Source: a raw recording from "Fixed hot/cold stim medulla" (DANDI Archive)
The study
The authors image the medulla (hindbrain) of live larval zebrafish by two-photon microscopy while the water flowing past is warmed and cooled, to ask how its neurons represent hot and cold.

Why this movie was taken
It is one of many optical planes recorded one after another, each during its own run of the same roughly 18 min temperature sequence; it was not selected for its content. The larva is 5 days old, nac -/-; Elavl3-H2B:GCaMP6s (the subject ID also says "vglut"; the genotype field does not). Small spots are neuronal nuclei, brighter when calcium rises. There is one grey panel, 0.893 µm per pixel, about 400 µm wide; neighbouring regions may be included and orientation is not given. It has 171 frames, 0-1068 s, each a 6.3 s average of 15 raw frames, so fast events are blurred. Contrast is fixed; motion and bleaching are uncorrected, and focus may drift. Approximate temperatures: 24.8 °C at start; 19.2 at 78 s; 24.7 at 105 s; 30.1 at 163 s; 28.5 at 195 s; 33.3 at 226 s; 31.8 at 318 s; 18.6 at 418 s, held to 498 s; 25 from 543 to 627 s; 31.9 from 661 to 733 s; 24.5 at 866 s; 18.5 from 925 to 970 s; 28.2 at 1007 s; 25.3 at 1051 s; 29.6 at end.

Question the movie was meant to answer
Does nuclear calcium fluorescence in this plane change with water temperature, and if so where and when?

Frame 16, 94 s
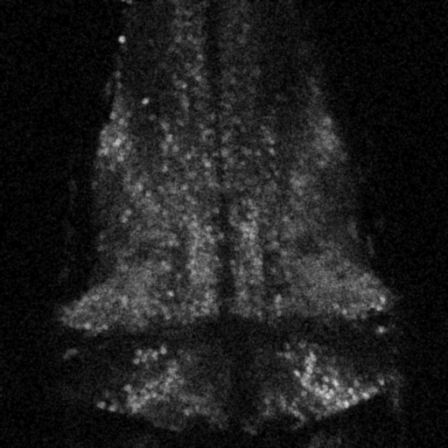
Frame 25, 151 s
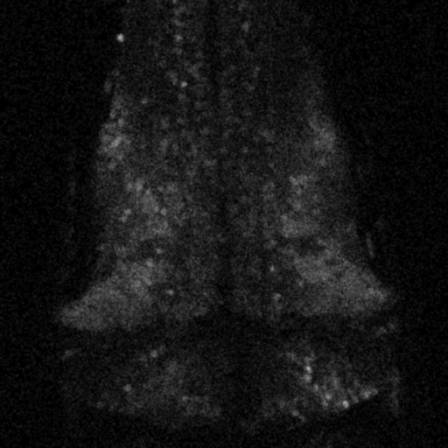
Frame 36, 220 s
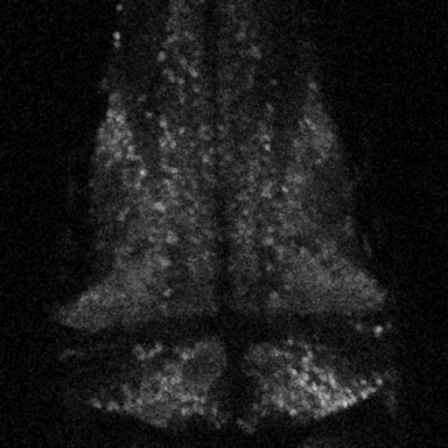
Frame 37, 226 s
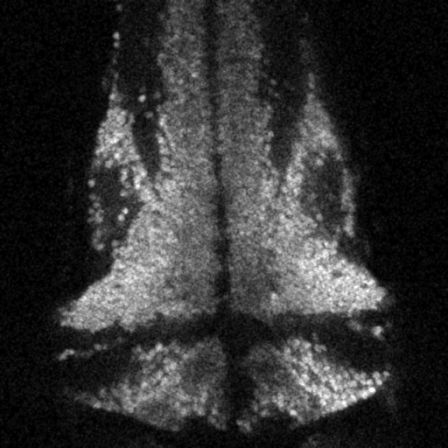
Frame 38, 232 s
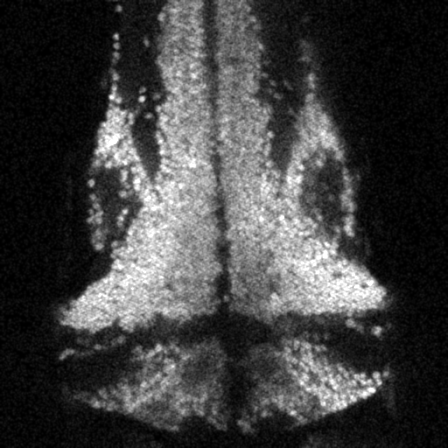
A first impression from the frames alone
A small bilateral set of nuclei lights near 30-32 °C before each mass event. Seen: a tight triad on one side and a chain on the other brighten at 163-182 s and again at 660-685 s, while most of the hindbrain is quiet, and in both cases a mass event follows within about 30-65 s. Two of the triad also glowed at 126-138 s at steady temperature, and the last warming below 30 °C barely engages them. Inference: they may be warm-threshold neurons, early arousal neurons or initiators of the mass event. Their spontaneous bout argues against pure heat specificity.

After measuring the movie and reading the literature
Few warm-recruited hindbrain cells, not the flare's trigger
Three touching hindbrain cells in a fish larva lit up both times the water passed about 30 °C, and a matching group across the midline did so clearly only once; they also glowed in the cold and do not appear to start the tissue-wide brightening that followed.

First, what failed or could not be tested. The set repeats only in part: at the second warming 3 of 3 triad nuclei pass 5 SD but 0 of 2 chain nuclei do, though two faint dots are visible there. Ablation, isolated temperature steps and tail recording, which the causal claims need, cannot be run on this file.

What is seen. When the water reaches about 30 °C, three touching nuclei at the edge of one hindbrain column and a short chain across the midline brighten together in frames 28-31, by 12-19 SD in four nuclei and 4 SD in the fifth. One nucleus from each side correlates at 0.98, at 6.3 s resolution. Focus is an unlikely cause here: in this plane 19 nuclei rise at both warmings and 1 falls, and two of the triad fire at steady 24.8 °C without their touching neighbour. In three other movies 14-19 nuclei fall at both warmings, so motion or inhibition may contribute there.

The triad is part of a sparse minority: 19 of 600 nuclei, 11 of them among 469 in the hindbrain, against 2 of 600 expected by chance. Three of five other movies have such nuclei (38, 42 and 35 of 600); planes 6 and 9 of the same fish have none. A mirror-paired population is not supported here (1 pair, p = 0.28) nor in fish 90, which is lopsided; it holds only in plane 3.

Heat specificity is not supported for these cells. Four of five are bright in both of the first two cold periods (R1 in the second only), none clearly in the third, and a third of other hindbrain nuclei in the plane are cold-bright too. The response fades while the water stays at 31.9 °C. None responds at 28.4 °C, but the plane has drifted by then, and 17 of 38 co-risers in plane 3 are raised at that step.

Initiation of the mass event is disfavoured. Four of five nuclei dim before the first event. The lower-image lobes lead: 0.85 of their rise at frame 111, against 0.21 and 0.27 near the triad and chain. Plane 3 has the warm-recruited nuclei and no mass event; plane 6's first event starts as cooling begins. A source in another plane is not excluded.

Inference: these are cells recruited by heat or by heat-evoked swimming or arousal; the data cannot separate the two. The nearest paper opened, PMC10545542, shows bilateral hindbrain recruitment for swimming without heat. I found no source paper. Heat-responsive hindbrain cells are what the study was built to find, so interest is low.

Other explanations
1. Initiators of the mass event (about 4%). Tests that would decide it, ablation or photoactivation, cannot be run.
For: precede it by 30-65 s in 2 of 2 events of this movie.
Against: at frame 111 the triad and chain neighbourhoods are at 0.21 and 0.27 of their rise, against 0.85 in the lower-image lobes and 0.44 in the left lateral base; at frame 36, 0.08 and 0.14 against 0.31. In plane 9's second event the upper column leads instead (0.71 against 0.17 at frame 107). Plane 3 has 38 co-risers and no mass event. Plane 6's first event comes at about 327 s, as cooling begins. A source in an unrecorded plane is not excluded.
2. Warm-threshold sensory neurons (about 20%, nested in the main explanation).
For: 0 of 5 respond at 28.4 °C.
Against: cold and isothermal activity. The 28.4 °C step also comes after drift. In plane 3, 17 of 38 co-risers do exceed isothermal level at that step, so no common 30 °C threshold holds.
3. Heat-evoked swimming or arousal (about 45%, nested).
For: isothermal bout of a subset, fading during steady heat, spiky traces in fish 90 and plane 3.
Against: no behaviour record; image-motion test gave no usable signal.
4. Temperature-driven focus shift (about 10%).
For: sideways shift follows temperature (-1.2 to +1.2 px in frames 23-37). In three other movies 14-19 nuclei FALL at both warmings, against 35-42 that rise, so part of those counts may be motion or inhibition.
Against in this movie: 19 rise and 1 falls. L3 and R1 dim while the shift stays. L1 and L2 light without their touching neighbour L3.
5. Chance (about 3%): 19 of 600 against 2 expected, though neighbouring pixels are not fully independent.

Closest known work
PMC10545542 (opened, passages) is the nearest. Same: sparse hindbrain reticulospinal cells recruited on both sides together; medullary ones encode forward swimming. Differs: electrical or visual drive, identified V2a cells, no temperature stimulus in the passages read. What is left as new: only that a few unidentified nuclei repeat at about 30 °C.
PMC6134141 (opened, passages). Same: hindbrain calcium imaging with swim-locked and stimulus-locked groups, including bilaterally paired regions. Differs: visual motion at 22-26 °C, no heat.
PMC13121368 (opened, passages). Only cites the preoptic area for temperature navigation.
PMC5053426 (opened, passages). Heat-induced failure of neuronal calcium responses in Drosophila; bears on the mass event only.
PMC10849091 (tried, not available). Temperature navigation through preoptic area and habenula, known here only from its citation in PMC13121368.
From memory only, not a test: published whole-brain imaging of heat-evoked swimming in larval zebrafish describes heat ON, OFF and motor cell types in the hindbrain, which would make this ordinary.

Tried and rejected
Sequential registration to a running template drifted, giving 20 px against 14 px by direct registration, because the mass event changes the image; direct registration with a second local pass was used for this movie's traces.
Plane 9's second window was cut to frames 105-106 because its mass event began at about 666 s.
Frame-to-frame shift and correlation gave no usable swim signal.
A looser two-threshold list gave 37 co-risers including R1 and R2; the 5 SD test excludes both.
Claim of a mirror-paired population dropped after the mirror test failed in 3 of 4 movies.
Could processing have produced it? Averaging 15 raw frames blurs timing and can make separate bouts look simultaneous at 6.3 s, so the synchrony is only at that scale; it cannot create the triad. The single optical plane can miss or exchange cells with drift, which may be why the chain is weak the second time and all are silent the last time. Fixed contrast with gamma was inverted before measurement.

